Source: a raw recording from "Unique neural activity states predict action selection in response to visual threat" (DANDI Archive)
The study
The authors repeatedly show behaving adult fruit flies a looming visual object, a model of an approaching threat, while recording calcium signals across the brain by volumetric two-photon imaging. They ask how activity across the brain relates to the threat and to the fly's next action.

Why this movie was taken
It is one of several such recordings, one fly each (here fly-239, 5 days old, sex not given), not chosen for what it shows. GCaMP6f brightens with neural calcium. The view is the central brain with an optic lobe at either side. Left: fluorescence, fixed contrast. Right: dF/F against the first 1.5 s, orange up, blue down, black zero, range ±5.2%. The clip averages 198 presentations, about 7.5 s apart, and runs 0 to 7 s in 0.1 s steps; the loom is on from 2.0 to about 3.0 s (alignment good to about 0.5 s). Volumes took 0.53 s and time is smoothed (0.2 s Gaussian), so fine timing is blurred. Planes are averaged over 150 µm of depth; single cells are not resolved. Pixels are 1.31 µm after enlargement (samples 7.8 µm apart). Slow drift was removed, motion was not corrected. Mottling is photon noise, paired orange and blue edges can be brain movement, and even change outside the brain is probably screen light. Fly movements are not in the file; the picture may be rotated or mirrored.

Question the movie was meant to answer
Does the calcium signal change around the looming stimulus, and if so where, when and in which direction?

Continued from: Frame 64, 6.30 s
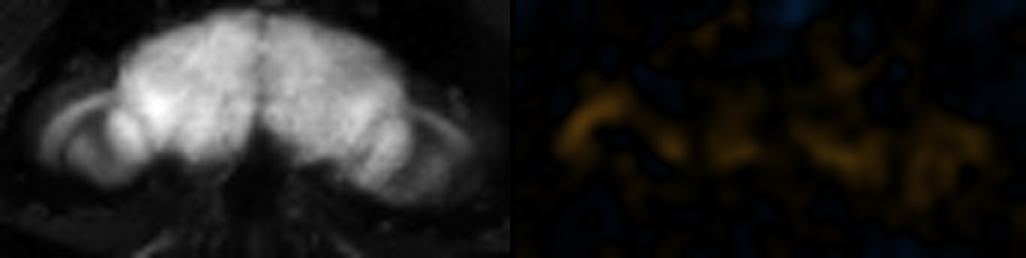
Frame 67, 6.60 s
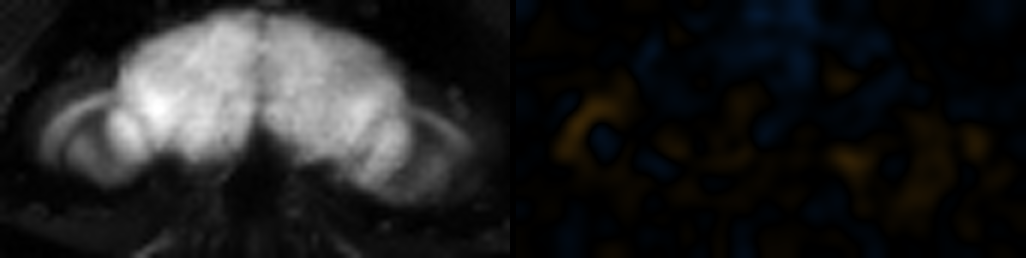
The central brain's late rise is now mostly ending, and the shallow decrease above it takes over more tissue. Calcium signal falls smoothly over 0.3 s: the decrease spreads across the upper part of both hemispheres and down beside the midline, while the lower bands fade, leaving the clearest remnant laterally in the weaker hemisphere. Waning arousal or walking-related activity could lower both sides together. The tissue-free surroundings stay level, so stray light is not the cause, but the decrease is no larger than the pre-loom drifts and slow fluctuation could explain it.

The optic lobes fade too, but keep more of their rise. In the formerly stronger hemisphere, the arc in the outer neuropil weakens by about a third, and a small round decrease appears just inside it, in dim neuropil that was slightly raised at 6.3 s. This opposite pair could be different layers changing activity or slight movement.

The thin rise along the upper edge has nearly gone, removing one sign of movement. The upper decrease supports carryover from one loom to the next, but the fading lower bands support it less.

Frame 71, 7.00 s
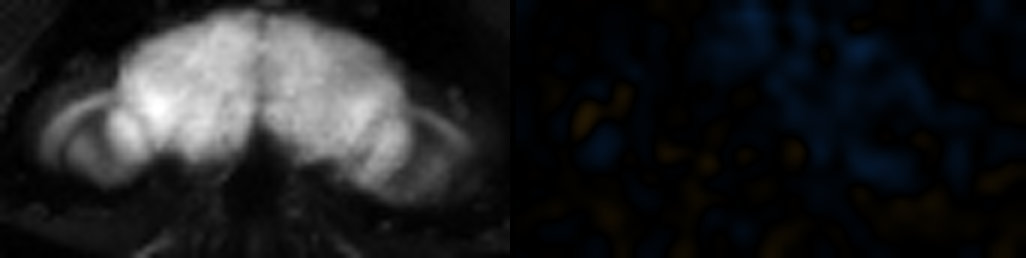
The late rise now ends almost everywhere, leaving the brain slightly below baseline about 0.5 s before the next clip would begin. In the weaker hemisphere, the lateral central remnant fades steadily and reverses by 7.0 s, while a decrease beside it broadens medially and most of the optic-lobe arc disappears. In the formerly stronger hemisphere, the outer optic lobe keeps only a small rise beside the recent decrease, which lies in dim neuropil between the outer layers and the bright rounded lobe.

Reduced arousal or walking-related activity could cause this broad decline, but it resembles the pre-loom drifts in size, so slow fluctuation or movement remains possible. The low upper brain again matches 0.0 s, more closely than at 6.3 s, modestly supporting carryover.

Overall, the lateral, lopsided rise from about 2.5 to 3.6 s is the clearest loom response. The fall beside the upper midline, which began during the loom, and the later one in the optic lobes also exceed the pre-loom drifts, but their cause is unknown; the late rises are less certain.

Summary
In flies, looming-sensitive visual projection neurons are known to carry expansion signals from the optic lobes to optic glomeruli in the lateral central brain (PMC5293491), where some contact escape-driving neurons. In this averaged recording, the brain showed only weak drifts before the loom at 2.0 s. From about 2.5 s, calcium rose in the probable lobula complex and lateral central brain, strongly in one hemisphere and weakly in the other, with a small patch in the outer optic lobe. It grew mostly in place, peaked at about 3.0 s as expansion ended (near +10% in the stronger lobula complex and +6 to 7% in the central brain beside it), and faded to a remnant by 3.9 s. GCaMP6f decay probably prolonged the signal.

Beside the upper midline, signal fell as the response rose, from about 2.4 s, two to three times as far as the stray-light dimming outside the brain. From about 3.1 s the fall spread, covering both optic lobes by 3.6 s and recovering by about 4.6 s, last in the stronger side's optic lobe. A weak central rise followed, joined by the outer optic lobes around 5 to 6 s, and mostly faded by 7.0 s. Inhibition, rebound or behaviour could explain these changes; a sideways brain shift explains little of them, but movement in depth could contribute.

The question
Yes for where and in which direction, only partly for when. Calcium clearly rises in the lateral central brain and probable lobula complex from about 2.5 s (clear at 2.70 s), is strongest at about 3.0 s, and is still strong at 3.30 s. It is bilateral but uneven, far exceeds the drifts at 0.00 s, and fills tissue without an equal paired fall. Four other flies recorded the same way also responded on both sides, in similar places. The decreases, beside the upper midline at 2.80 s and more widely at 3.60 s, are probably loom-related in this fly, but their cause is uncertain, and a broad decrease appears in only one of the other four. Slow rises around 5 to 6 s recur in the others with varying strength, so they may belong to the loom cycle, but they are small. Slow volumes and alignment error prevent ordering regions in time. One fly's average cannot show trial variability, cell identity or a link to its next action.

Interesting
1. The response is strongly lopsided, about three- to fourfold in peak fluorescence change. Two other flies differ about twofold between sides and two are nearly balanced. Loom direction, unequal optics or turning behaviour could cause this. I am confident of the asymmetry, not its cause. Alternate the loom's side and sort trials by turning.

2. The probable lobula complex responds strongly while the curved outer optic lobe layers do not rise. A small, dim outer patch on the stronger side does rise, by a few per cent, and the display understates it. Looming selectivity may emerge between the layers, or brief, mixed responses may cancel in the depth average. I am only moderately confident of the contrast, and less of the anatomy. Image individual layers faster, with cell-type drivers for T4/T5 and LPLC2, and compare looming with dimming.

3. Signal falls below baseline beside the upper midline during the loom, and in both optic lobes only as excitation fades; indicator decay alone cannot do this. The two different onsets suggest more than one cause, such as local inhibition and reduced walking-related activity. I am fairly confident of the decreases in this fly, but movement in depth remains possible. Add a calcium-insensitive red reference, track walking, and silence candidate inhibitory neurons.

